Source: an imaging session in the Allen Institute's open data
# Inhibitory neurons of visual cortex in a mouse that ran, rested and hardly answered

This mouse was supposed to lick whenever a flashed picture changed. It did so for 2 of 337 changes, no more than its stray licks would have hit by chance. It ran for most of the first 37 minutes, then sat almost motionless for the remaining 23 while the pictures kept coming. The session therefore shows the same inhibitory neurons of primary visual cortex receiving the same images in two states, with almost no licking or reward to complicate the comparison.

The state changed more than the size of their responses. During running, the cells divided by depth: superficial cells tended to climb when an image failed to appear, while deeper cells more often followed the images and fell without them. At rest, some of the cells that had followed the images began to climb in the gaps too, and the average response to a flash broke into three beats about a quarter of a second apart. Throughout, the population distinguished the pictures and marked the changes that the mouse left unanswered.

## The cells and the experiment

Cortical inhibitory neurons come in several families. Parvalbumin (PV) cells inhibit the cell bodies of excitatory neurons, and somatostatin (SST) cells inhibit their dendrites. VIP cells mainly inhibit other inhibitory cells, especially SST cells, which inhibit them in return. Lamp5 and Sncg cells are common in and near layer 1, where feedback from other areas arrives. In this five-month-old male, the calcium indicator jGCaMP8s was targeted to all inhibitory neurons. The families cannot be told apart here, so every assignment of a cell type below is a guess.

Eight planes, each 400 µm wide, were imaged about 11 times a second at nominal depths of 4 to 270 µm, covering roughly layers 1 to 3. True depths were probably greater, since even the top plane held dozens of cells. Together the planes held 535 cell bodies once 60 probable second views of the same cell were set aside. Activity is given as ΔF/F, the percentage by which a cell's fluorescence exceeds its quiet level. The population began to respond within about 50 ms of image onset, as expected if stimulus and imaging times agree.

One of eight natural images appeared for 0.25 seconds every 0.75 seconds, with grey in between. It repeated several times before changing, and 4% of flashes were omitted. Five minutes of grey preceded and followed the hour of images, and a repeated film closed the session. By the session's place in the protocol, these images were the mouse's second set and no longer entirely new.

Why the mouse did not perform is unknown. Each of the seven logged rewards, five of them free, was followed by at most one lick within three seconds. Satiety, an extinguished habit, a dry spout or a faulty lick sensor could all look like this.

## 1. Movement acts as a switch

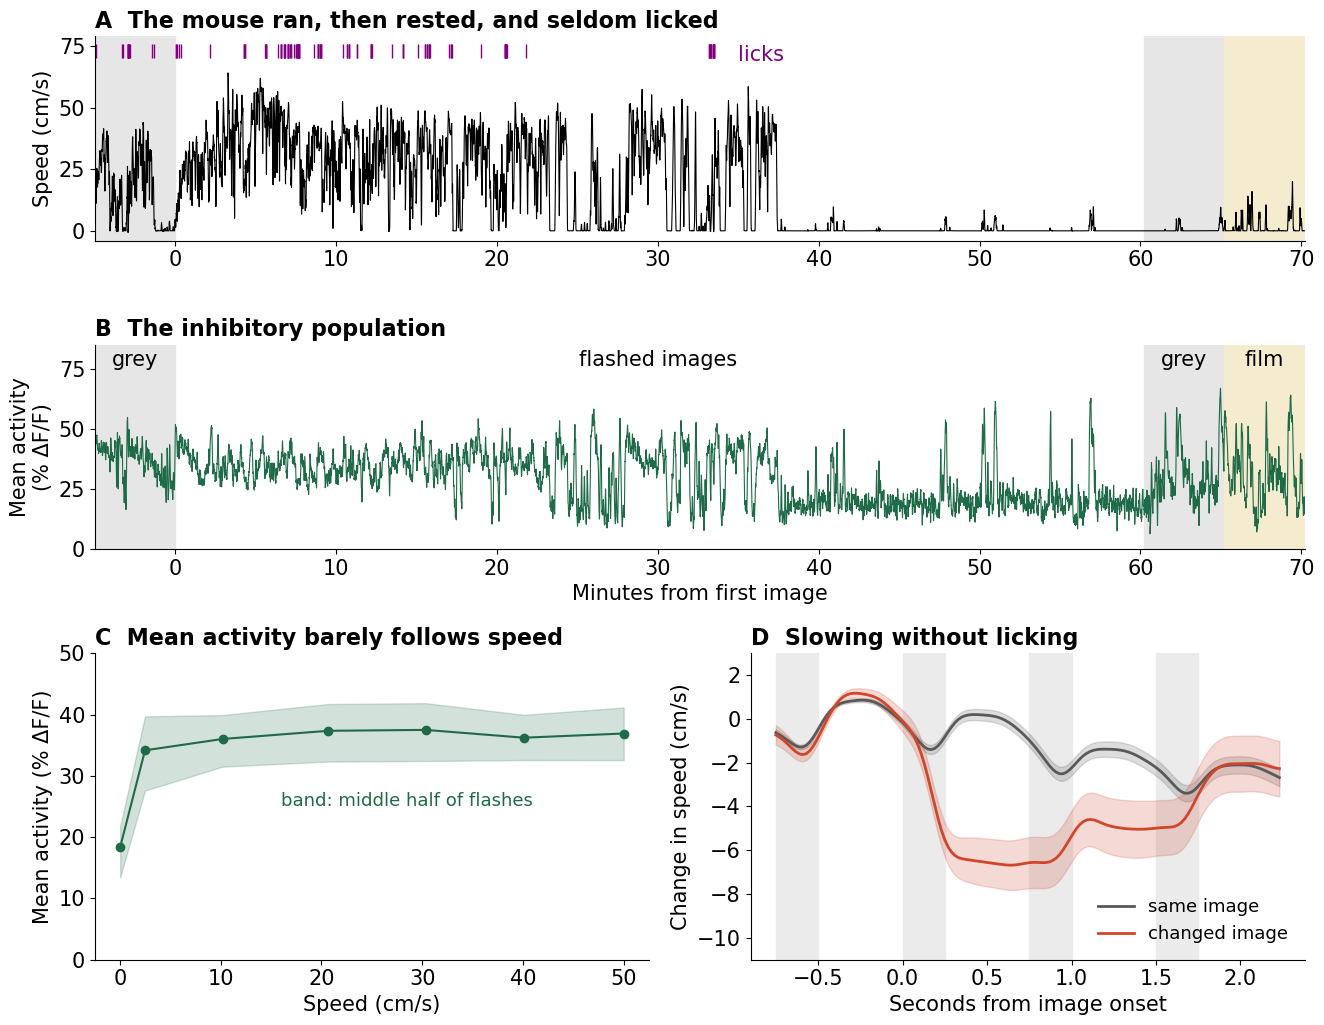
Most inhibitory cells moved together between a low and a high level of activity (panels A and B). Between minutes 23 and 37, when runs and pauses alternated, 464 cells (87%) were reliably more active during running and 24 (4%) were less active. The population averaged 40% ΔF/F in the runs and 16% in the pauses. Because the levels alternated repeatedly, fading of the indicator cannot explain them.

Speed hardly mattered to the population average (panel C). Over the first 37 minutes, activity was about 18% when the mouse was still, 34% below 5 cm/s, and 36–37% at every speed from there to beyond 45 cm/s. During the long rest, brief shuffles averaging only 4.5 cm/s brought the population to 45%, higher than sustained running at 32 cm/s had.

The flat average hid weaker, opposed trends. About 39% of cells grew brighter with speed and 18% dimmer, typically by 6–8% ΔF/F over 40 cm/s, against a step of about 20% between stillness and running. Small shifts of focus could contribute to these slopes.

A step of this kind suggests an arousal signal that accompanies movement, perhaps carried by acetylcholine or noradrenaline. Other work shows that running raises the activity of VIP, SST and PV cells alike during visual stimulation (Pakan et al., 2016, eLife). No pupil measurement was available here, so "running" and "rest" stand for whole states that include arousal.

## 2. A missing image divides the cells by depth

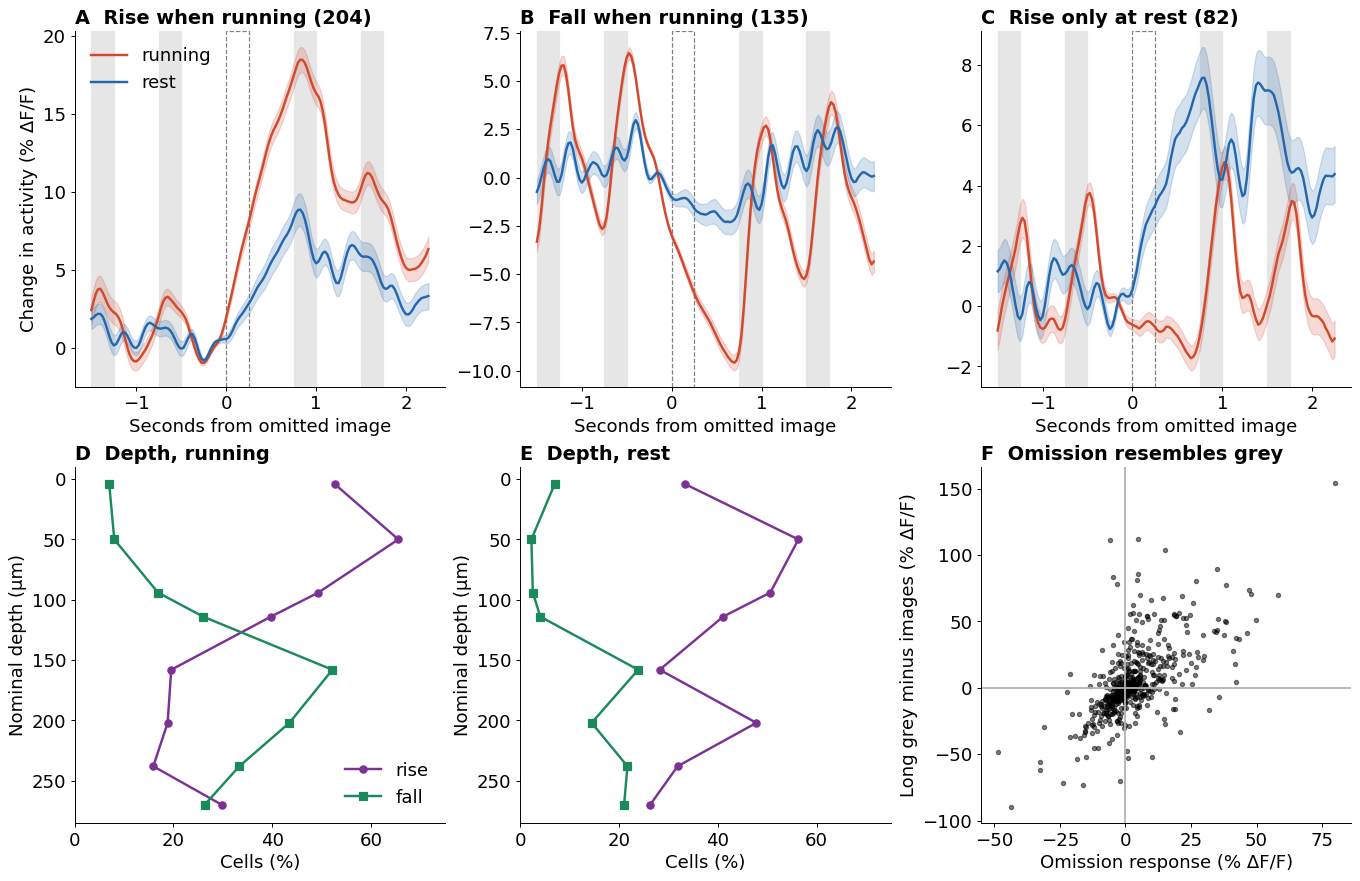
When an image was omitted during running, 204 cells (38%) rose and 135 (25%) fell (panels A and B; grey bars are images, and the dashed box is the missing one). Late in the gap, the rising cells stood on average 15% ΔF/F above their level at the same point of the previous cycle. The falling cells stood 9% below it. Nearly all the falling cells, 97%, were excited by ordinary flashes, so their fall is most simply a loss of visual drive.

The two groups lay at different depths (panel D). In the four upper planes, down to 114 µm, 52% of cells rose and 15% fell. In the four lower planes, 21% rose and 38% fell. Rising cells peaked at 66% of the population at 50 µm and made up only 16% at 238 µm. The upper and lower planes were imaged by different beams, but falling cells also grew steadily commoner with depth within the upper four. Within a plane, near neighbours were no more alike than distant cells.

Each cell's response was stable during running: across cells, early and late omissions gave a rank correlation of 0.90. The rise was the same whether the mouse sped up or slowed during the gap (14.8% and 14.7%). The depth difference held among the cleanest cells and after all surrounding fluorescence was subtracted. It was weaker, with 35% against 25% rising, when only sharp calcium transients were counted, a measure that showed almost no falls.

VIP cells are known to ramp up during omissions of familiar images in this task (Garrett et al., 2020, eLife), and they are probably many of the rising cells. But 53% of cells in the most superficial plane also rose. If that plane lay in layer 1, where VIP cells are a minority, other types may share the behaviour. The falling cells are plausibly PV and SST cells, which are almost always excited by gratings when they respond at all (Bugeon et al., 2022, Nature).

## 3. The rise resembles a return to the grey-screen level

A response to a missing image invites the reading that cortex predicted the image and registered an error. Two observations favour something simpler.

First, the rise began about 0.25 seconds before the image was due, when nothing unexpected had happened yet. The same climb occurred in ordinary grey intervals and was cut short after each image arrived. During an omission it continued until about 0.1 seconds after the next image appeared.

Second, a cell's response to omission matched its behaviour during minutes of plain grey, when no image was due. Of the rising cells, 78% were more active while the mouse ran before the task than while it ran during the first five minutes of images. Of the falling cells, 85% were less active. Across all cells, this preference for grey correlated with the omission response at 0.64 (panel F). During running the sizes were also similar: the median rising cell gained 11% ΔF/F in an omission and 15% on prolonged grey.

At rest, the grey period after the task gave a correlation of 0.62. There, however, the rising cells gained over three times as much as in a resting omission, mostly after the first 25 seconds. Something slower, perhaps arousal, also shapes the grey-screen level.

The stream of images probably holds these cells down, and an omission lets them recover towards the level they would keep without it. This fits the known suppression of VIP cells by high-contrast stimuli (Millman et al., 2020, eLife). It does not exclude an added, learned expectation, which irregularly timed images could test.

## 4. At rest, a further group of cells rises in the gaps

Rest weakened the rise in the original 204 cells from 15% to 6% ΔF/F. Yet the number of rising cells stayed about the same: 220 rose at rest. Of these, 82 had shown no reliable rise during running (panel C of the omission figure), and 25 of those had reliably fallen. No cell made the opposite reversal, from rising during running to falling at rest.

The newcomers lay deeper, at a median of 180 µm against 94 µm for the original group, and they blurred the division by depth (panel E). At 202 µm, the share of rising cells went from 19% to 48%. During running, the 82 cells behaved on average as ordinary visual cells, gaining 2.1% ΔF/F with each flash and losing 1.3% in an omission. At rest they lost 0.6% with each flash and gained 6.3% in an omission.

Most rest came late, so elapsed time is a rival explanation. However, cells identified only from early running and the final rest also appeared to switch in between. They rose by 7.5% in 13 omissions that fell in pauses, and changed by −0.5% in 22 omissions during later runs, a small sample at the edge of statistical reliability. The reversal survived full subtraction of surrounding fluorescence. It was a slow, modest change, though: when only sharp calcium transients were counted, just 27 cells rose at rest, against 146 during running.

One possible mechanism is that each image brings these cells both excitation and delayed suppression. Arousal would strengthen the excitation enough for it to win. At rest the suppression would dominate, and omitting an image would release the cell. Whatever the cause, a rise at an omission is an unsafe marker of cell type unless the animal's state is known.

## 5. In long rest, the flash response breaks into three beats

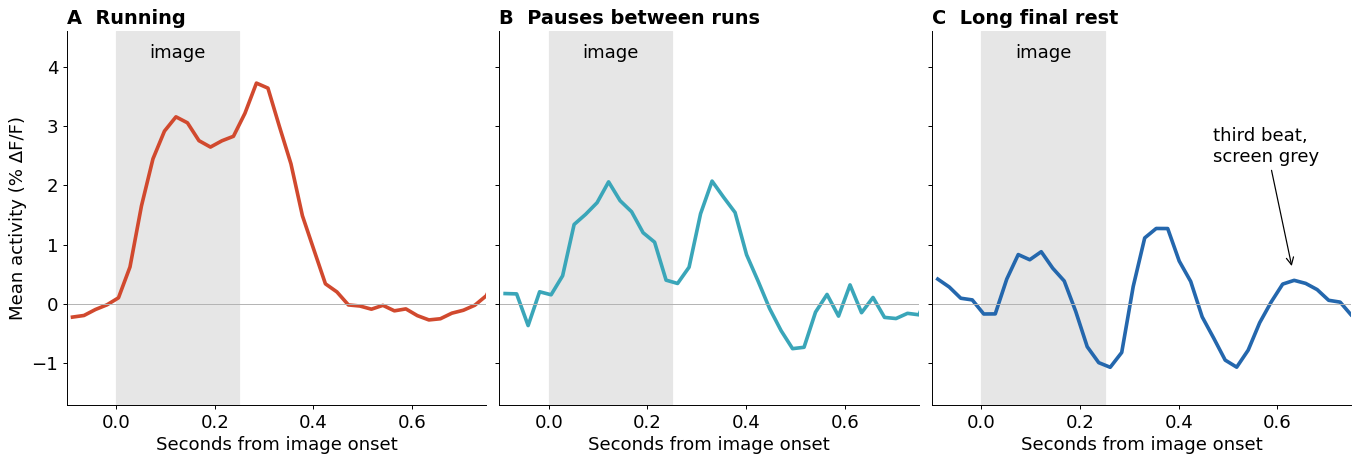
During running, the population answered a repeated image with a plateau that lasted through the flash, with a second peak just after it ended (panel A). In all, 79% of cells were reliably more active in the 0.45 seconds after onset than just before it. At rest only 22% were, and 35% were less active. The running count includes most of the cells that rise in omissions, whose climb was already under way. Only 37% of cells were reliably more active just after an image than just after an omitted one.

The resting cells were still being driven, but in pulses. Averaged over flashes in the long final rest, the population peaked about 0.09, 0.37 and 0.62 seconds after onset, with troughs between (panel C). That spacing corresponds to about 4 Hz. The first two peaks can be responses to the image appearing and disappearing, so the case for a rhythm rests on the third. It came when the screen had been grey for more than a third of a second, so neither a new visual event nor stray screen light can account for it.

The third beat was small, standing 0.53 ± 0.06% ΔF/F above the activity on either side, and was individually reliable in 123 cells (23%). It was clearer still in the surrounding mesh of inhibitory axons and dendrites. Subtracting all of that fluorescence left about 60% of the beat and roughly halved the number of cells.

The beat was absent during running. In pauses between runs, the plateau had already split in two, but the third beat was not reliable (0.11 ± 0.10%; panel B). It may need a deeper quiet than merely standing still. It also vanished from cycles in which the image was omitted, and no 4 Hz rhythm stood out on the grey screen afterwards. It behaves as a quickly fading echo of the last flash.

Electrical recordings show that familiar gratings evoke oscillations near 5 Hz in mouse visual cortex (Gao et al., 2021, Journal of Neuroscience). The beats here may be the inhibitory side of that rhythm, perhaps a rebound in the loop between thalamus and cortex. A quarter-second flash would suit such a resonance, because its onset and offset fall one cycle apart. The match is imperfect: the published oscillations, though larger in still mice, also occur in moving and aroused ones.

## 6. Unanswered changes reach both the cortex and the legs

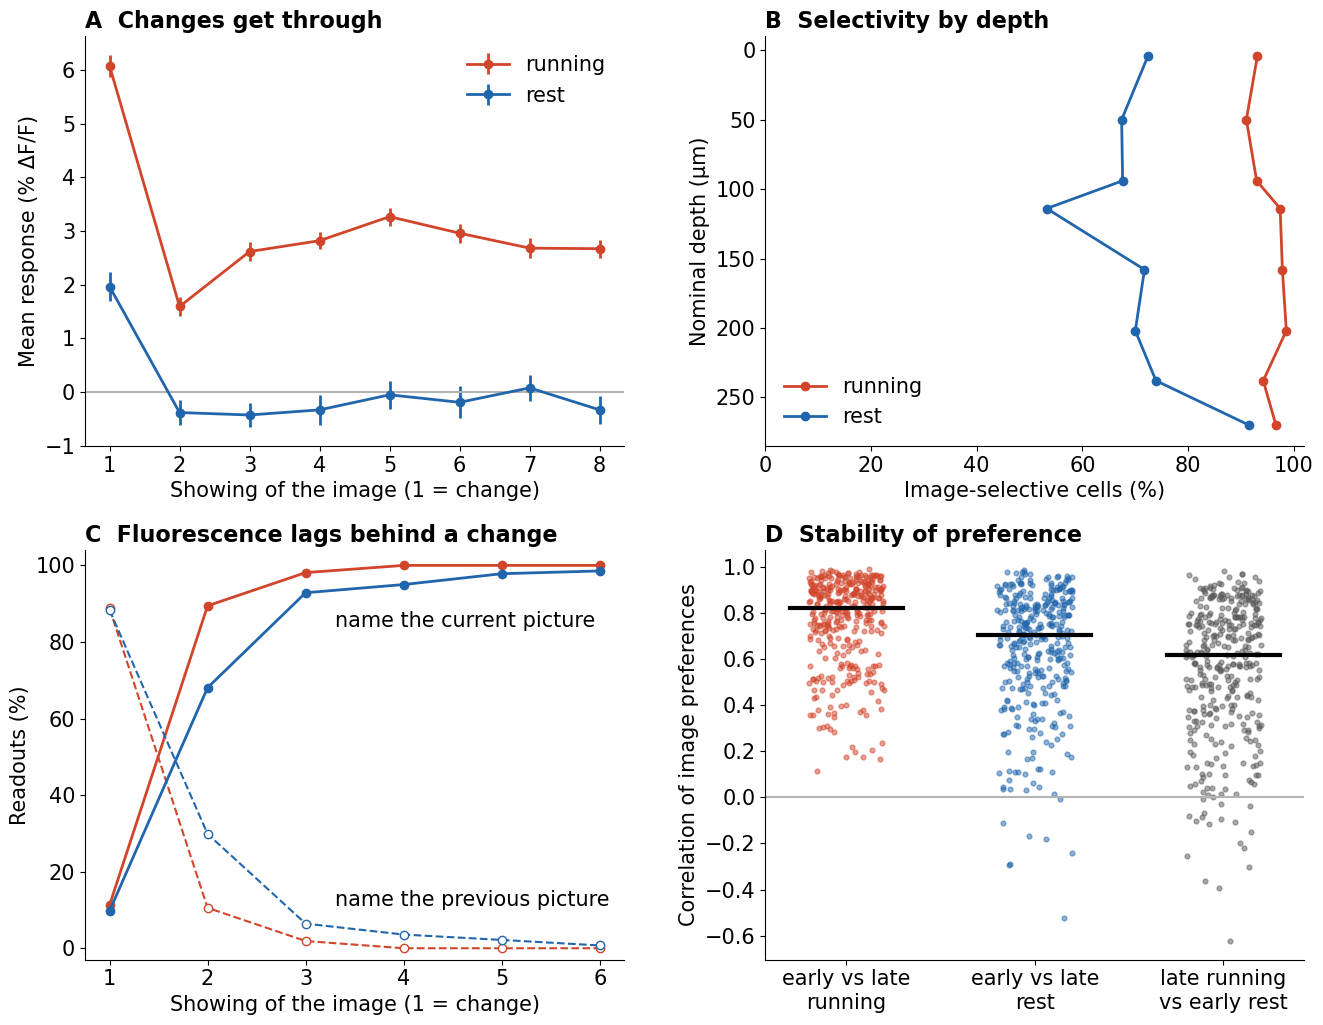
During running, a changed image evoked a mean response of 6.0% ΔF/F, against 2.7% for a well-repeated one (panel A). The change response exceeded the response to repeats of the same picture in 302 cells (56%) and was smaller in only 3. At rest, repeats gave almost no net response, 0.1%, but changes still gave 2.1%, and 132 cells (25%) were reliably enhanced. The extra response was gone by the second showing.

A cell's extra response to a change was unrelated to its response to an omission (correlation −0.01). These cells therefore do not carry a single signal for all unexpected events. The likeliest source of the change response is fast adaptation, in which a new picture arrives through inputs that the previous one has not weakened.

The mouse registered the changes too. At 147 changes during running with no lick nearby, it slowed by 6.4 cm/s on average, against 1.1 cm/s after repeats (panel D of the first figure). The slowing depended on the new picture, ranging from nothing to about 15 cm/s, and omissions also slowed the mouse, by about 4 cm/s. Larger inhibitory responses went with greater slowing, even among changes to the same picture (correlation 0.29). Slowing did not simply cause the response, which was still 5.1% on the 51 changes with little or no slowing. The hesitation could be a remnant of the trained habit of stopping to lick, or an untrained orienting reaction. Either way, at least while the mouse ran, its failure at the task was not simply a failure to see.

## 7. Image identity survives the change of state

Although the cells shared so much of their activity, their levels depended on which picture was being shown. This was true of 94% of cells during running and about 70% at rest. During running it held at every depth (panel B). Once a picture was repeating, the population identified which of the eight it was 98% of the time during running and 90% at rest, on trials held out for testing; chance is 12.5%. A readout built during running still scored 79% at rest. Even the cells that rose in omissions were informative: 100 of them identified the picture 82% of the time during running, against 97% for 100 falling cells.

These levels built up over several flashes. After a change, the pattern of fluorescence took about a second to move halfway to that of the new picture. On nearly nine in ten first showings, a readout built on repeats still named the previous picture (panel C). Slow decay of calcium and of the indicator is the likely cause, so the lag is not evidence of a memory. With the carry-over discounted, the first showing alone identified the new picture almost always during running and nine times in ten at rest.

Preferences were fairly stable (panel D). Among the two-thirds of cells selective in both states, the median correlation between early and late preferences was 0.82 within running and 0.70 within rest. Between late running and early rest it was 0.62. The single best image was less secure, staying the same in 49–55% of these cells within a state and 41% across states. Shifts in gaze or pupil size could contribute to the difference.

Preferences were barely clustered. Cells in one plane less than 50 µm apart had a mean preference correlation of 0.13, against 0.09 for cells more than 300 µm apart. Neighbours may pool slightly overlapping excitatory inputs, though shared background light could produce a difference this small.

Almost no cell ignored everything. At rest, about one cell in ten showed no detectable effect of images or omissions, but during running only 2 cells did. Just one cell was unresponsive in both states, and it was among the 93% that followed the film. Cells too dim to be detected are missing from this count.

## What this session suggests

In this one mouse, upper visual cortex contained two opposed patterns of inhibitory activity: a mostly superficial one that grew in the absence of images, and a mostly deeper one that followed them. Both operated without successful task performance. The boundary between them shifted between running and the mostly later rest, as did the timing of the visual response, while picture identity and a smaller response to change were preserved. The most useful next fact would be the molecular identity of the cells that switched sides, since they could be a distinct type or simply cells whose excitation and suppression are closely balanced.

